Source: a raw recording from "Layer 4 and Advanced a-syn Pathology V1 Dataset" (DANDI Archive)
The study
Preformed fibrils of alpha-synuclein, which seed Lewy-like aggregates, were injected into mouse primary visual cortex (V1), and neuronal calcium was later imaged there in living mice, in layer 4 and at an advanced stage of pathology.

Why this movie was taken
It is one of many recordings made to follow neuronal activity; this one belongs to the late-stage Thy1-jRGECO1a set. It is a spontaneous run in mouse 1160, 12 months after injection; the file does not say whether fibrils or a control were injected. Two-photon imaging of jRGECO1a, a red calcium indicator in excitatory neurons: it brightens when they fire and does not label aggregates. Left: fluorescence, fixed contrast. Right: rise above baseline (dF/F against each pixel's 30th percentile, 0 to +32%) in the same field; fine speckle is noise, embossed edges are tissue motion. Raw frames 900-1499 of 3000 at 10 Hz, 4 averaged per frame (0.4 s), 0 to 59.6 s. Rigidly aligned and smoothed in time and space, so brief events are blunted; bleaching not corrected. No stimulus is described. Scale and depth not given; the picture may be rotated or mirrored.

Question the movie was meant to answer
What spontaneous calcium activity, if any, occurs in this field, where and when, and is any of it shared between sites?

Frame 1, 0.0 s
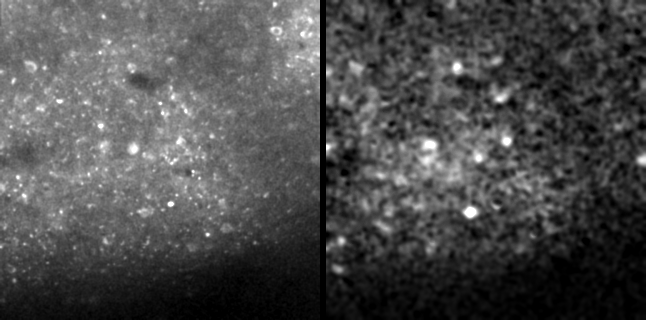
The excitatory neurons of mouse visual cortex are being watched at rest, and at this first moment a handful of them already hold raised calcium. When such a neuron fires, calcium enters through voltage-gated channels, binds jRGECO1a and brightens it, then is pumped out over a longer time than the spikes themselves lasted. Somata should therefore report recent firing, and the neuropil the pooled signal of many dendrites and axons. Alpha-synuclein aggregates can disturb synapses and excitability, but this mouse's injection is not stated and aggregates are not labelled, so the recording can only show which sites are active and whether they act together.

A few pale rings, probably somata with indicator excluded from the nucleus, lie among diffuse neuropil and many bright puncta. The puncta could be neurites cut in cross-section, indicator stored in lysosomes, or autofluorescent lipofuscin; dark patches are probably vessels. About six compact sites stand well above baseline, several matching soma-like bodies, including one beside the upper vessel-like gap, and central neuropil is faintly raised. The two brightest central bodies show little rise, so stored brightness is not activity. The active sites are elevated together, but their onsets precede the movie, so shared timing cannot yet be judged.

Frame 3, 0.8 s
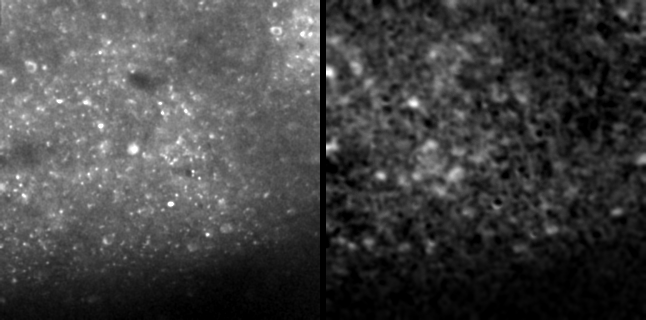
The neurons that were active at the start are now clearing their calcium, while a few other sites rise. The lower central soma is still near the top of the dF/F range at 0.4 s, when the site beside the upper vessel and the two central-right sites have already weakened; by 0.8 s they have fallen to about 12-15% dF/F, still above the neuropil around them. Pumps and exchangers are probably extruding calcium after a brief spike burst, at a pace plausible for jRGECO1a in other work. The lower soma also fades in raw fluorescence while nearby puncta stay, which favours calcium decline over a focus shift.

The falls overlap, suggesting nearby firing times, but shared indicator kinetics would make any recently active cells decline together, so synchrony remains unproven. Activity is not uniform: a compact site left of the vessel, matching a newly bright punctum, is strongest at 0.8 s, and another farther left is up by 0.4 s and persists. Central neuropil stays patchily raised, probably from continuing or slower-clearing input in dendrites and axons.

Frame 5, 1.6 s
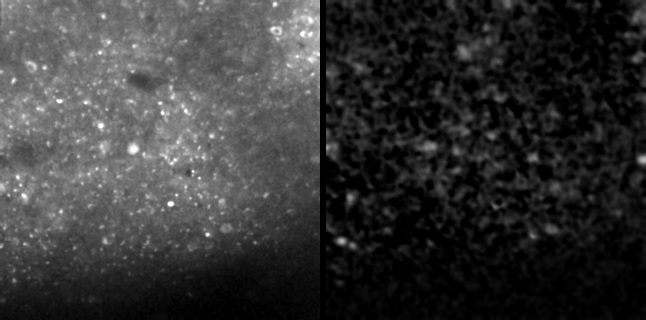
The population's shared calcium signal is subsiding: diffuse neuropil fluorescence falls across most of the field, more steeply from 1.2 to 1.6 s, and the central cluster of sites sinks with it. Dendrites and axons are probably extruding calcium after a shared episode of input ended, so the central elevation noted earlier was not sustained. A slight focus shift could also dim the whole field, although the major bodies and vessel-like gaps hold their places.

The compact site left of the upper vessel weakens by 1.2 s and is gone by 1.6 s, as its punctum dims. That suits a brief calcium transient in a neurite or small soma, but a structure moving through focus would look similar.

Some sites keep their own timing. A patch just above that vessel appears by 1.2 s and persists, a lower-left pair stands out by 1.6 s, and a pale soma-like body at lower right stays modestly raised. Probably a few neurons fire independently of the shared decline.

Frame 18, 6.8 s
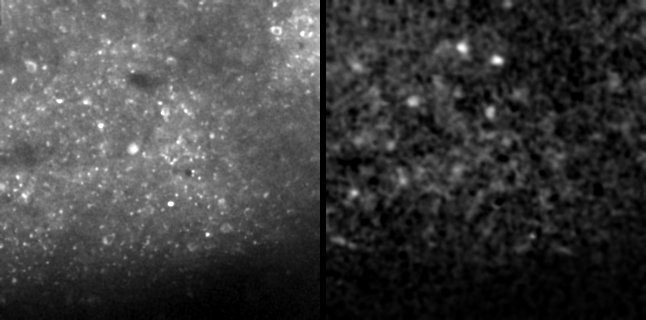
Individual neurons keep firing at their own times, and some sites now repeat. The pale soma beside the brightest central body builds up to 3.2 s and is back near background by 4.0 s, as expected for a short spike burst followed by calcium clearance. The punctum left of the upper vessel, lit at 0.8 s, rises again at 4.0 s and at 6.8 s, brightening in raw fluorescence too. Recurrence favours real calcium transients there over a chance focus change.

Between 4.4 and 5.2 s neuropil drops about 8% below baseline across the whole field, then is raised everywhere by 6.0 s. The static puncta keep their places, sharpness and brightness through the dip, which neither a shift of the focal plane nor a loss of light would allow. Most likely the dendrites and axons lost calcium together in a brief network lull and regained it when shared input returned; neuropil calcium follows the local field potential closely in other cortical recordings (PMC9950142).

By 6.8 s two soma-like bodies, one up and right of the vessel and a ring below it to the right, stand out with the two recurrent sites above and left of the vessel. The lower ring was already rising at 6.0 s, so this is loose overlap, possibly coordinated.

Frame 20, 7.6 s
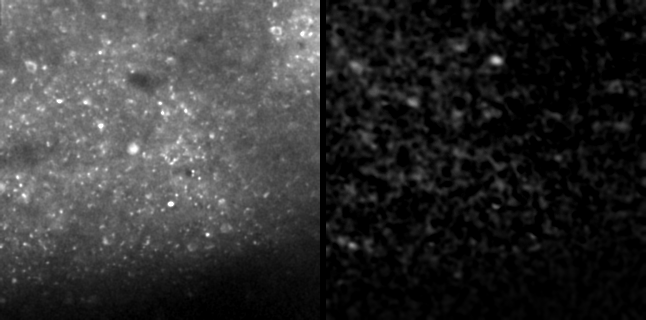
The cluster of active sites is now clearing its calcium, but its members peak at different moments. The soma up and right of the upper vessel rises further at 7.2 s while the site above the vessel and the ring below it are already fading. By 7.6 s those two are almost back to the surrounding level, whereas the upper-right soma is weaker but still the strongest site. Probably it fired later or longer than its neighbours, so the overlap at 6.8 s looks like staggered spiking within about a second rather than one synchronous burst. A uniform focus shift would not easily produce these opposite changes.

The recurrent punctum left of the vessel holds until 7.2 s, then weakens, while the soma farther left stays modestly raised.

Neuropil also drops across the field between 7.2 and 7.6 s, most clearly on the right. The pattern of fine puncta is unchanged across the drop, so falling shared input is the more likely cause than a shift of the imaged plane, although it lowers the background under each site and so makes their clearance look a little steeper.

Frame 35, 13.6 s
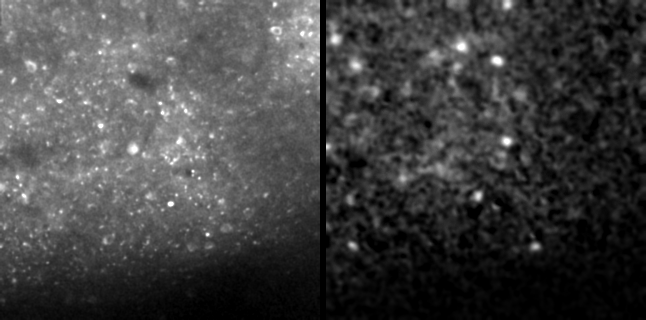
Excitatory neurons move from staggered, solitary firing to the clearest joint activation since the opening. The recurrent punctum left of the upper vessel has its fourth transient, strong from 10.4 to 12.0 s and almost gone by 12.8 s. As that ends, a site at the vessel's upper edge rises, peaks at 12.8-13.2 s and is fading at 13.6 s.

By 13.6 s many separated sites are raised: the site farther above the vessel, the soma up and right of it, the far-left ring and several lower bodies. A soma right of the brightest central body also lights up in raw fluorescence. Central and left neuropil rises with them by about 5%, so shared synaptic input probably recruited these cells within 0.8 s, while the recurrent punctum stays out.

Neuropil had sunk to about baseline at 12.8 s, as it dipped before the 6.0 s rise, and the fine structure of the tissue is unchanged through the swing. A short lull followed by shared input therefore fits better than movement, especially as somata brighten selectively while the brightest bodies barely change. Spike order within this episode is unresolved.

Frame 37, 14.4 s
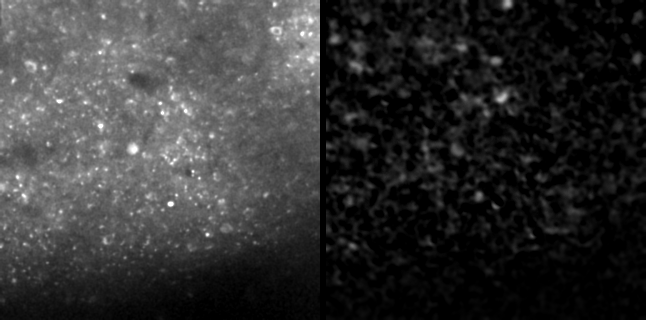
The jointly activated neurons begin clearing calcium at different times, before the whole field drops. By 14.0 s the soma right of the brightest central body has lost over a third of its rise and the site above the vessel and the lower-right site are weakening, while the soma up and right of the vessel, the far-left ring and a lower central site hold. That lower central site lies just above the soma that was bright at 0.0 s, so it is probably a different neuron. The early decliners probably fired earlier or more briefly, so the joint activation at 13.6 s contains staggered cell responses.

At 14.4 s neuropil and nearly all sites fall together, faster than in the preceding 0.4 s. The tissue's fine structure stays in register, so this is probably the shared calcium signal ending rather than the plane moving. In other Thy1-jRGECO1a mice the indicator half-decays in only 0.11-0.18 s (PMC6181368), so a drop this quick is within its reach once input stops.

A compact site below and right of the vessel rises against the drop, probably a late-firing neuron. The top-edge site stays raised.

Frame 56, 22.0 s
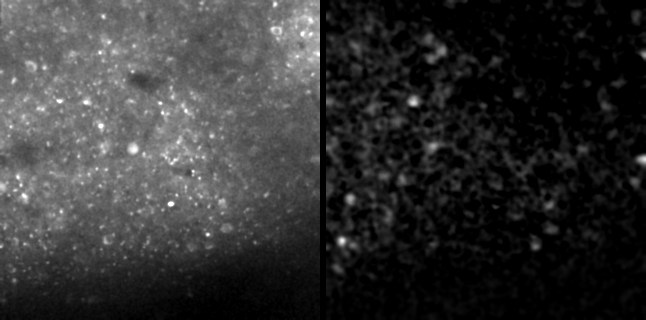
The joint activation has ended, and local sites produce strong calcium signals while the surrounding network is quiet. Two right-side sites fire at about 15.2 s. By 16.8 s the recurrent punctum left of the upper vessel and a compact site near the left edge, flanked by weaker neighbours, both saturate the dF/F range and are brighter in raw fluorescence, although neuropil is about 4% lower almost everywhere. By 18.4 s the left-edge site has lost much of its rise while the punctum stays saturated to 19.2 s, suggesting longer or repeated firing there. The static puncta hold their brightness through this low, so it is more likely reduced shared input than a focus shift.

Neuropil recovers by 19.2 s. The site above the vessel then has a strong transient of its own, at the top of the range at 20.0-20.4 s, with modest rises at the far left. The punctum meanwhile falls only part of the way and climbs again at 21.2-22.0 s. Its repeated activity, strongest in low neuropil, suggests local drive or intrinsic excitability rather than field-wide input. By 22.0 s neuropil has dropped again at upper right, and the pale soma beside the brightest central body is modestly raised.

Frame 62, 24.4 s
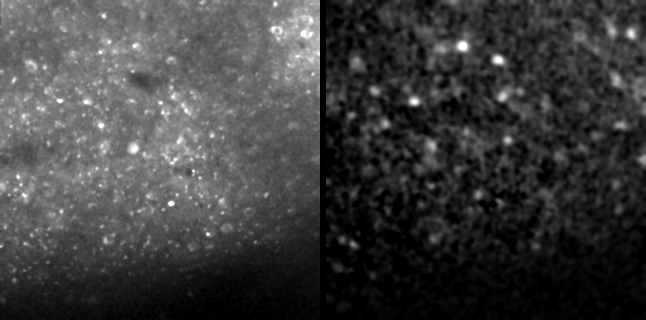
Activity passes through the excitatory network in two overlapping bouts over about two seconds, the first mainly on the left, the second reaching sites right of and above the upper vessel. The pale soma beside the brightest central body peaks at 22.4-22.8 s. The recurrent punctum saturates dF/F from 22.4 to 24.0 s, and at 22.8 s a thin process lights up obliquely leftward from it, faintly visible in raw fluorescence too. The punctum is therefore probably a small soma or thick dendrite, and the process a neurite carrying spike-driven calcium. The process has mostly faded by 23.2 s while the punctum stays saturated, as expected if thin neurites clear calcium faster.

Sites right of and below the vessel and at lower right follow at 23.2-23.6 s, then those above it at 24.0-24.4 s. Neuropil on the left rises about 5% at 22.8 s while the right is slightly below baseline, sinks by 23.6 s, then rises again as the right reaches its peak at 24.4 s. A travelling wave of synaptic input, known in other cortical recordings, could start this, but the second rise on the left suggests a local bout followed by a broad one. The punctum's strongest event came with raised neuropil around it, weakening my case for purely local drive.

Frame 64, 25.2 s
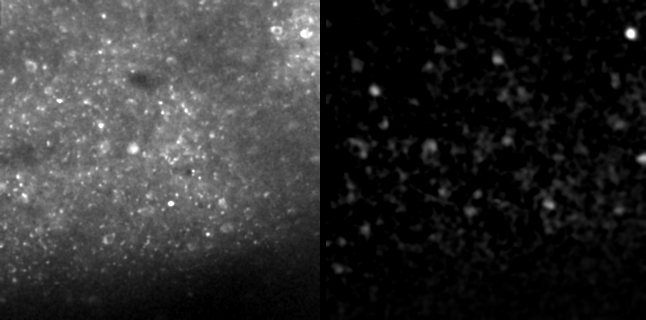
The shared activation is ending, but firing is handed to other neurons rather than stopping. By 24.8 s the recurrent punctum and the site right of and below the vessel have lost about half of their rise or more, and the site above the upper vessel has begun to fall, while neuropil is still raised. The cells are therefore probably clearing calcium individually. The soma up and right of the vessel clears later, as it did at 7.6 s.

Meanwhile, a bright soma in the upper-right corner climbs and dominates dF/F by 25.2 s, a right-edge site peaks near 24.8 s, and a pale soma-like body at lower right brightens in dF/F and raw fluorescence. These late risers could extend the rightward sequence, but the pale soma beside the brightest central body rises again at 24.8 s and a soma left of the punctum strengthens, which weakens my travelling-wave reading further.

Neuropil collapses almost everywhere between 24.8 and 25.2 s, by some 5%. The fine puncta stay in register and dim much less, so loss of shared input is the likelier cause, and the opposing somatic rises favour genuine firing by single cells as it ends.

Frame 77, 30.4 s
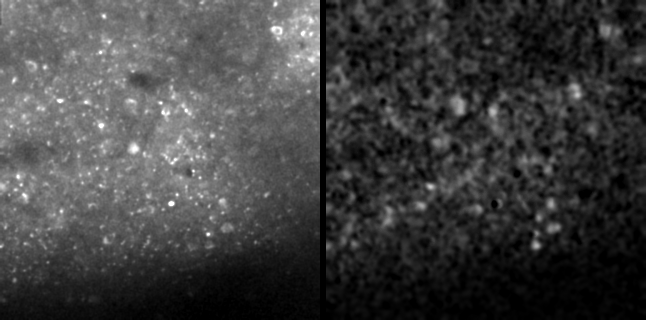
The network passes through a near-silent trough, then re-engages, first in neuropil and then in a new set of neurons. By 26.0 s almost every site is at or below baseline, including the upper-right corner soma that dominated at 25.2 s, and neuropil is about 6% low. The static puncta keep their brightness and sharpness, so this is probably a real lull in which dendrites, axons and somata lose calcium together, not a move out of focus. A lower-left site stays raised to 26.8 s, and the corner soma fires again at 27.2 s.

Neuropil returns by 28.0 s, is confined mostly to the left at 28.8 s, weakens at 29.6 s, then rises across most of the field at 30.4 s. A soma just below the upper vessel and a lower-right group of sites are up by 29.6 s, before that last rise, so these cells probably began firing ahead of the broad input. At 30.4 s the soma below the vessel and a ring to its right stand out in raw fluorescence as well.

The brightest lower body becomes a hole in the raised neuropil, supporting calcium-insensitive stored fluorescence there and arguing against simple uniform brightening.

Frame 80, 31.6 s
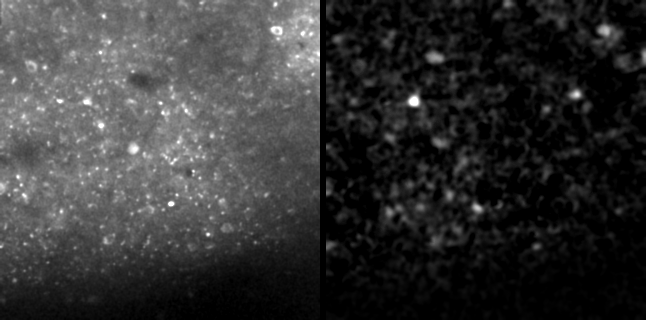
The network's activation moves through a changing set of excitatory neurons, then leaves a few firing as the shared signal drops. By 30.8 s the soma just below the upper vessel is losing calcium and most of the lower-right group no longer stands out, although the lowest of that group peaks now. A cell between the pale soma and the brightest central body, a lower central site and a lower-left site climb together. This near-simultaneous recruitment within raised neuropil suggests common input, though spike order within 0.4 s is unresolved. The first two sit about a cell's width from sites that fired earlier, so they are probably new recruits rather than repeats.

The recurrent punctum joins at 31.2 s and saturates dF/F at 31.6 s, brightening in raw fluorescence, while a broader patch up and left of the vessel also comes up. Neuropil collapses during that last step, with the fine structure of the tissue unchanged, so shared input has probably ended. Since the punctum began before the collapse and grows through it, it probably fires late in shared episodes as well as in quiet periods.

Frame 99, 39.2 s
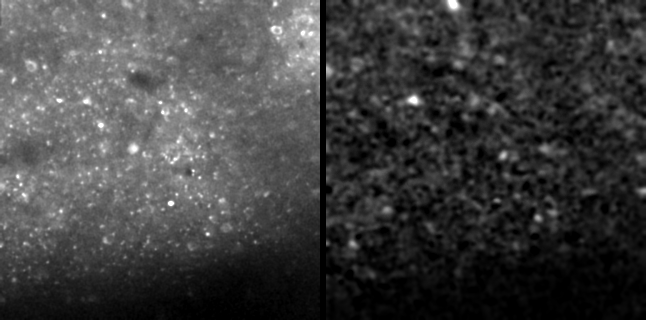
The network goes through another round of recruitment, with different neurons leading each phase, then a near-silent trough and a new onset. The recurrent punctum stays at or near the top of the range from 31.6 to 33.6 s and is still strong at 34.0 s, through both low and recovering neuropil, so it probably fires repeatedly. The lower central site recruited at 30.8 s stays strong with it to 33.6 s, and a site at the upper vessel's left edge peaks at 32.8-33.2 s.

By 35.2 s neuropil recovers and sites below and right of the vessel rise together, some persisting at 36.8 s, which suggests shared input to neighbouring cells. The punctum has dropped out, so my idea that it fires late in shared episodes does not hold generally. A right-side lower site is among the strongest at 36.8-37.2 s.

From 37.2 to 38.0 s nearly everything sinks to baseline while the puncta stay unchanged, so this is probably another network lull. A compact lower-right site, raised since 34.0 s and weaker at 36.8 s, stands out again through it, favouring its own firing.

By 39.2 s neuropil is raised field-wide and the punctum returns with a very strong top-edge site, although that site's edge position makes it less secure.

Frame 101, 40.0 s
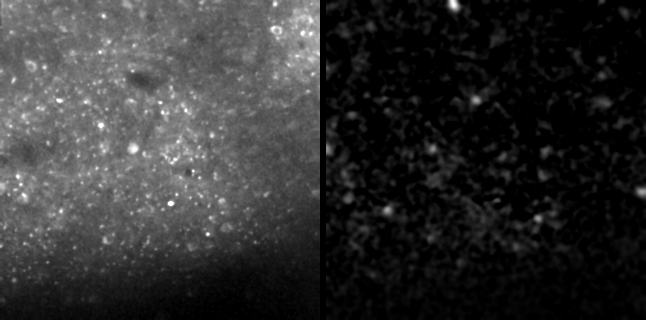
The network hands its activity from the recurrent punctum to other neurons before the shared signal drops. The punctum loses about a third of its rise by 39.6 s while neuropil is still raised, and is gone from dF/F and raw fluorescence by 40.0 s, so its early decline is probably calcium clearance after a brief burst. By 39.6 s the right-hand neighbour of the soma just below the upper vessel, a body beside the brightest central one and a lower-left site have brightened. Common input could recruit these separated cells, with the punctum leading this time; it therefore has no fixed place in shared episodes.

By 40.0 s neuropil falls about 5% almost everywhere, and a compact site among the central puncta fades with it. The static puncta keep their brightness across the step, so the shared input has probably ended. The three newly recruited sites remain visible, as do the lower-right site and those at the top and right edges, so sustained or slowly clearing calcium outlasts the shared signal. A weak neuropil patch below the body beside the brightest one also lingers, possibly its own dendrites.

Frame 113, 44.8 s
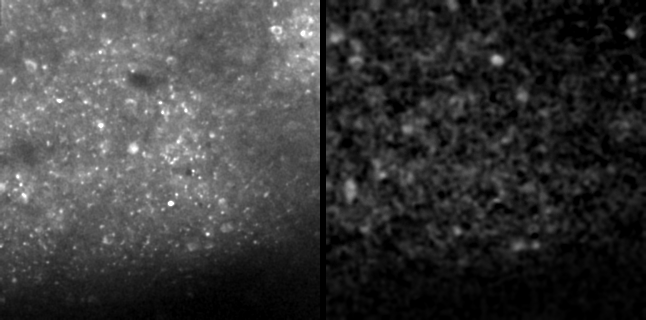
The network keeps a relay of brief, local firing going while the shared signal stays weak, then begins re-engaging broadly. By 40.8 s the top-edge site has cleared and the compact lower-right site peaks. The right-hand neighbour of the soma below the upper vessel, raised since 39.6 s, is now joined by that ring-shaped soma, which peaks at 41.2 s and outlasts it at 41.6 s. At 29.6 s the ring-shaped soma had been active first, so these adjacent cells fire at slightly different times without a fixed order.

The recurrent punctum is only moderately raised at 41.6 s, very strong at 42.0-42.4 s, bright in raw fluorescence too, and almost gone by 43.2 s. A site right of and below the vessel follows almost the same rise, so the two may share input, although one pairing could be chance. The surrounding neuropil is low to modest, so large transients do not require field-wide activation.

The soma up and right of the vessel is raised by 43.2 s and stays so, suggesting repeated or prolonged spiking. A left-edge patch follows at 44.0 s. By 44.8 s neuropil rises across the left and centre, with the far-left ring and a pair of pale lower bodies; common input is likely.

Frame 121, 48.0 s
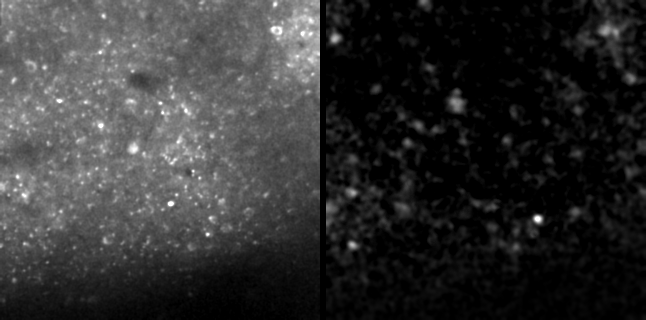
The network hands calcium from a local group below the upper vessel to scattered sites lower down, without lasting broad activation. The neuropil rise at 44.8 s weakens by 45.2-46.0 s, so the re-engagement I proposed was brief at most. The ring-shaped soma just below the vessel and its right-hand neighbour are rising together by 45.2-45.6 s, the soma more strongly and for longer. A compact site farther left is up at 45.6 s, and the recurrent punctum beside it has a short transient at 46.0-46.4 s. The ring farther right, seen at 6.8 and 30.4 s, saturates dF/F at 46.4-46.8 s, brightens in raw fluorescence and clears by 47.6 s, while the left pair fades earlier. Local shared input is plausible. Their alignment along the scan direction makes a small motion contribution possible, but the different time courses favour calcium.

A compact lower-right site is strong from 46.8 s through 48.0 s, suggesting repeated firing, whereas a lower-left one peaks at about 47.6 s and then weakens. At 48.0 s neuropil falls while the puncta keep their brightness, so shared input has probably dropped; the soma below the vessel and the upper-right corner group stay raised.

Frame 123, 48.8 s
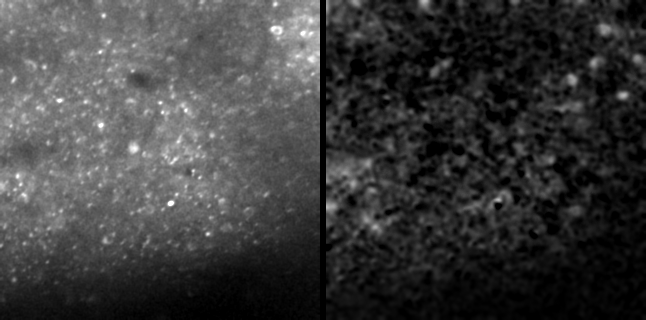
The network swaps its active cells: the earlier neurons clear their calcium, then neuropil and a different group of neurons rise together. By 48.4 s the compact lower-right site and the soma below the upper vessel have lost much of their rise, and by 48.8 s neither stands out. Their decay continues while the surrounding neuropil brightens, so it is probably calcium extrusion after firing stopped rather than simple field-wide dimming.

At 48.8 s modest neuropil elevation spreads over most of the field, strongest at lower left, where it was already patchily raised at 48.4 s. Several separate sites at upper right come up within the same 0.4 s, and one matches a pale ring that becomes clearer in raw fluorescence. Shared input to neighbouring neurons is likely, though their spike order is unresolved. The upper-right corner and top-edge sites were already active and persist.

The brightest lower body again becomes a hole, now with a bright crescent along one side, so movement probably contributes to the broad rise.

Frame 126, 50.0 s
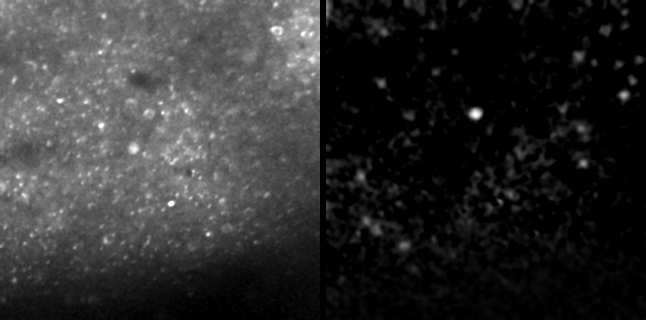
The network's broad signal peaks during the recording's clearest tissue movement and leaves one strongly raised cell, a ring-shaped soma below and right of the upper vessel and left of the ring that fired at 46.8 s. Its calcium signal rises modestly at 49.2 s, saturates dF/F by 49.6 s while neuropil weakens, and stays strong at 50.0 s. A spike burst is plausible, because it peaks after neuropil does. However, the fine puncta blur and dim by about 11% between 48.8 and 49.6 s, and the far-left ring turns into a dark hole at 49.2 s, so the imaged plane had shifted. The soma also shows a more complete ring in raw fluorescence at 49.6-50.0 s, so part of its brightening could come from moving into focus.

Patches at the far left are brightest at 49.2 s and clear soon after, and one upper-right site has already faded by then; these, too, coincide with the movement. A site left of the vessel and two on the right come up by 49.6 s and persist, as does the lower-left pair, so recruitment, if real, is staggered rather than synchronous.

Neuropil falls steeply between 49.6 and 50.0 s as the plane begins to return. Both the movement and the end of shared input probably contribute, so neither the broad rise nor its end can be read as pure calcium here.

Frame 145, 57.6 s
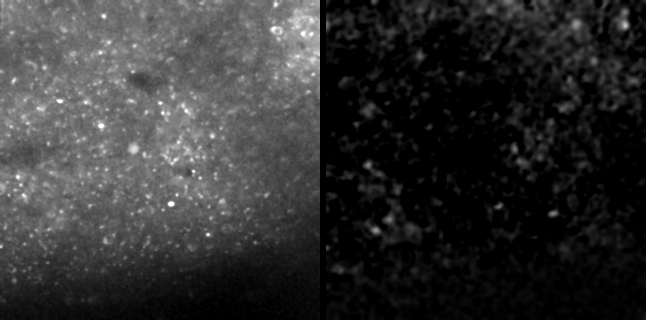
The network moves from one strong local signal to its most complete silence yet, then weakly re-engages. By 51.2 s the ring-shaped soma that saturated dF/F has mostly cleared, while its neighbour on the right, the ring that fired at 46.8 s, rises in dF/F and raw fluorescence and neuropil returns broadly. Shared input could recruit that neighbour. The site left of the vessel stays active to 52.4 s, suggesting repeated firing.

The shared signal then drains unevenly, first on the left. By 52.4 s neuropil remains mainly at right and lower left, and at 53.6 s only scattered sites stand out, including the left-hand ring again weakly, a lower-left site and a lower-right site.

From 54.4 to 56.4 s almost every site is below baseline and neuropil sinks to about 16% below it, the deepest low of the minute. The static puncta keep their sharpness and brightness and the brightest lower body does not dim with the neuropil, so neither a focus shift nor a loss of light explains it. Most likely spiking and input stopped across the field for about two to three seconds, as in the Down states that neuropil calcium reports elsewhere (PMC9950142). Neuropil recovers earliest at upper right and is patchily back at 57.6 s with the corner site, so uncorrected bleaching cannot explain the trough.

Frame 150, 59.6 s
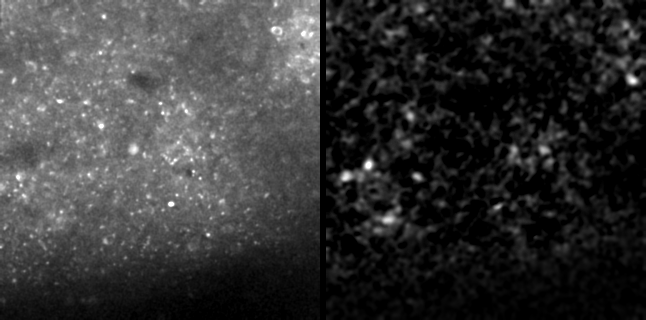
The network ends the minute with a local group of left-side neurons accumulating calcium while the shared signal stays weak. One compact site there climbs from 57.6 s, is strong by 58.4 s and stays so to 59.6 s, suggesting repeated firing. A site nearer the edge, the one that fired at 16.8 s, builds from 58.0 s and matches a bright raw punctum; another on the inner side joins at 58.8 s. Their staggered onsets suggest local shared input, though coincidence is possible.

Elsewhere, the recurrent punctum peaks briefly at 58.4 s and has cleared by 59.2 s; another site just below it rises only at 59.6 s. A right-edge site builds from about 58.0 s, and two central-right sites are up by 59.2 s. Neuropil rises modestly, then weakens at 59.6 s as the left group strengthens, which uniform refocusing would not readily explain.

Over the whole minute, local transients are thus the firmest evidence of activity. The field-wide rises and lulls are probably also real shared calcium, since the tissue's fine structure stays put through nearly all of them; the clear exception is the movement around 49 s.

